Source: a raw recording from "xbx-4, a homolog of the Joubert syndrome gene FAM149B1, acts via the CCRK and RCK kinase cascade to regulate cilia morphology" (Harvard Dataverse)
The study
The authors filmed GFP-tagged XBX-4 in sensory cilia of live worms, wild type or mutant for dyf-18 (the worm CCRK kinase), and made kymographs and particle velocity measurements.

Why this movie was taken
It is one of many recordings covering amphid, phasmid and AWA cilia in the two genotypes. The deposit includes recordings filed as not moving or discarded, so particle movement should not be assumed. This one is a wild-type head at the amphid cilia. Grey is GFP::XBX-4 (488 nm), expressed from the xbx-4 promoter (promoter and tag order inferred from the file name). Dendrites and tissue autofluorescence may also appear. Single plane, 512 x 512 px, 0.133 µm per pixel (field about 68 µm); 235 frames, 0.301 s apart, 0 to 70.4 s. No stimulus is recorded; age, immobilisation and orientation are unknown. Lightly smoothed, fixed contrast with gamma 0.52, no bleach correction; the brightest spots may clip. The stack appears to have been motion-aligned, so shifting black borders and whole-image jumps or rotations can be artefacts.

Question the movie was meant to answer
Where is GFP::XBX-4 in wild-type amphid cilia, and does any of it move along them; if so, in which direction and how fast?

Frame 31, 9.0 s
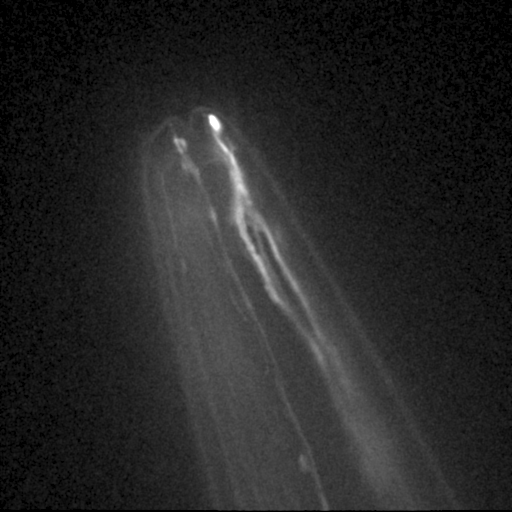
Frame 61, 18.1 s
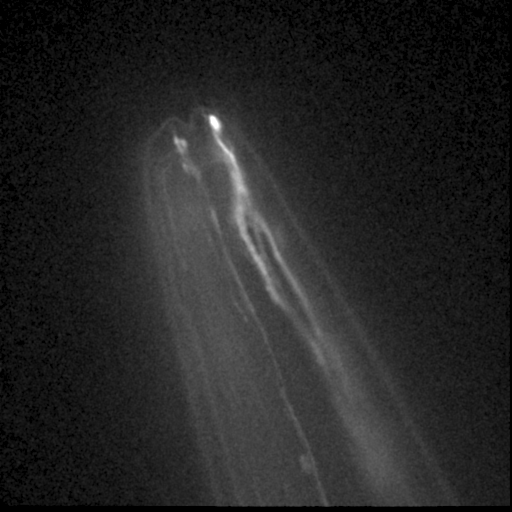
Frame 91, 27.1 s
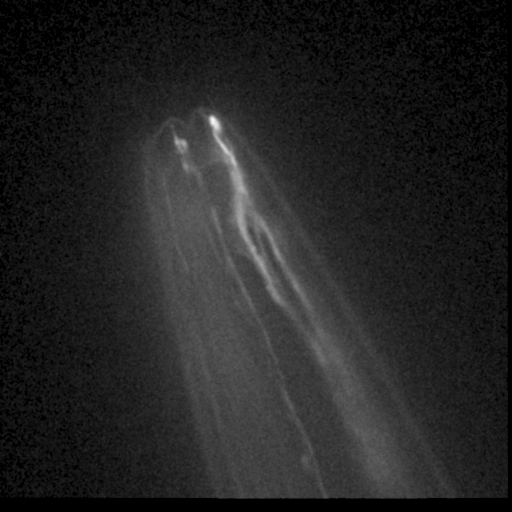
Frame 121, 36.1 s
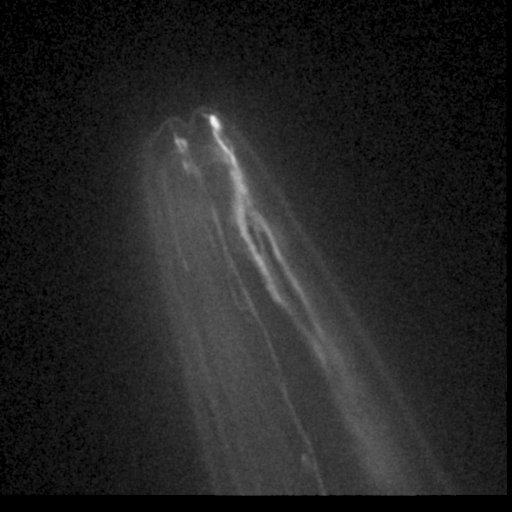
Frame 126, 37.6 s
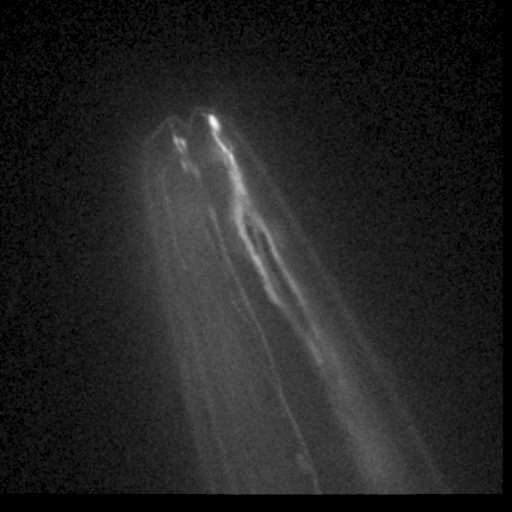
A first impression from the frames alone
XBX-4 patches travel tipward at about half the published middle-segment IFT speed. At least seven faint patches (about 5% above their surroundings) move tipward at 0.27–0.38 µm/s while the uneven brightness behind them stays put. Kinesin-II plus OSM-3 trains are reported at about 0.75 µm/s here. The narrow speed range over 2–3 µm looks directed rather than diffusive. Possible causes are slow kinesin-II-led entry, a separate slow carrier, or cilia tilted out of the plane. Tilt alone would need about 60 degrees to halve the speed, which seems hard to reconcile with several micrometres of bundle staying in focus.

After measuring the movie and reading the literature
Ciliary protein starts slowly, then speeds up tipward
In one live worm, an average of seven faint moving clusters of a tagged cilium protein travels towards the cilium tip at about 0.35 µm/s near the base and speeds up to about 0.6 µm/s further out, much as cargo trains entering worm cilia are already known to do.

What could not be tested comes first: no IFT or base marker, no tilt measurement and no usable mutant movie, so motor and mechanism are inference. The slow tracks come from seven events in one bundle of one animal; 0 of 5 other movies show them, and the only other informative one, wt_130, shows weak tipward movement at 0.85 µm/s.

Cilia are built by trains of IFT proteins. In C. elegans channel cilia slow kinesin-II brings trains through the transition zone and fast OSM-3 gradually takes over. The question is whether XBX-4 patches in a wild-type amphid bundle travel unusually slowly.

The movement is real. Kymographs show tipward diagonals beginning 7.0-7.3 µm behind the tip, with an ensemble speed of 0.35-0.40 µm/s and no matching signal away from the tip. Three of the seven events pass a strict amplitude threshold. The data were averaged across the bundle, smoothed and aligned by the authors, so I asked whether that could create the tracks: neighbouring lines show nothing, registration error is a fraction of a pixel, the border moves at about 0.05 µm/s, and three narrow lines agree. Moving fixed patterns do occur in this deposit, in wt_135, but on and off the cilia.

The comparison with half the published speed is weaker. The 0.7 µm/s figure is a middle-segment average from phasmid cilia, whereas these tracks lie next to the presumed base. Averaging the seven events shows one ridge that speeds up from 0.35 (0.30-0.40) to 0.60 µm/s (0.50-0.60) by 4.4-6.0 µm; the strict three agree, narrow lines less tightly. Further tipward the signal is lost in flicker. Slow, then faster, is the published profile: kinesin-II crosses the phasmid transition zone at 0.1-0.35 µm/s and then accelerates, and OCR-2 rises from 0.5 to above 1 µm/s. I infer that XBX-4 rides ordinary entering trains. One uniform tilt does not explain a change of speed, but a bundle steeper near its base could contribute.

Two things fit poorly: the slow stretch, 1.5-2 µm against a transition zone of about 1 µm, and wt_130. Either could reflect animal, cell or orientation differences. Fast or retrograde minorities are not excluded.

The source paper could not be opened. The record says velocities and kymographs were made, so movement itself is not new; whether a slow proximal phase was reported is unknown. A two-colour film with IFT and transition-zone markers would settle it.

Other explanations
(1) Foreshortening by a steeper proximal part, alone or added to slow entry (about 22%). For: single plane, unknown orientation, one animal; a bundle that flattens tipward would mimic acceleration. Against: tip to presumed base is about 7.3 µm in projection, near a full-length channel cilium; the change from 0.35 to 0.60 excludes one uniform tilt as the whole explanation, but not a local one. 
(2) IFT slowed in this animal by immobilisation, illumination or overexpression (about 11%). For: wt_130 is faster. Against: no direct evidence; conditions unrecorded. 
(3) A separate slow carrier, or XBX-4 detaching and rebinding so that its apparent speed is low (about 5%). For: kinesin-II's intermittent binding lowers its apparent speed. Against: not tested here. 
(4) Alignment artefact, fixed pattern or noise (about 2%). For: wt_135 shows such patterns in this deposit. Against: wrong speed, absent on control lines, confined to the proximal cilium, and the event average far exceeds random times (partly circular at 5.0-7.2 µm, where events were selected, but not at 4.4-4.8 µm, p about 0.02).

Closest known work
Nearest: PMC11043347 (opened in passages): kinesin-II, OSM-3, dynein and tubulin entering phasmid cilia; kinesin-II 100-350 nm/s across the transition zone, then faster; all components slower there. Same: direction, speed, position near base, acceleration. Different: phasmid, single molecules, slow zone about 1 µm, not XBX-4. Left as new: only that XBX-4 in one amphid bundle follows this form, over a somewhat longer stretch. 
PMC9300729 (opened in passages): cargo OCR-2, about 0.5 µm/s near the transition zone rising above 1; same form, different cargo, somewhat faster. 
PMC5145144 (opened in passages): GFP::RAB-28 about 0.7 (middle) and 1.2 µm/s (distal) in phasmid cilia, the standard segment averages. 
PMC13126320 (opened in passages) and PMC9391949 (opened in passages): XBX-4 biology, no transport speed in the passages read.

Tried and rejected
Free ridge-following of single tracks: jumps between tracks. Whole-movie speeds at 2.4-4.8 µm: flicker gives 2 µm/s or more without, and about 1.1 with, common-mode removal, so my earlier reading of 1 µm/s or more there is dropped. Apparent tip-to-base tracks in wt_135: alignment-carried pattern, also off the cilia. Mutant comparison: not possible in the two dyf-18 movies opened.

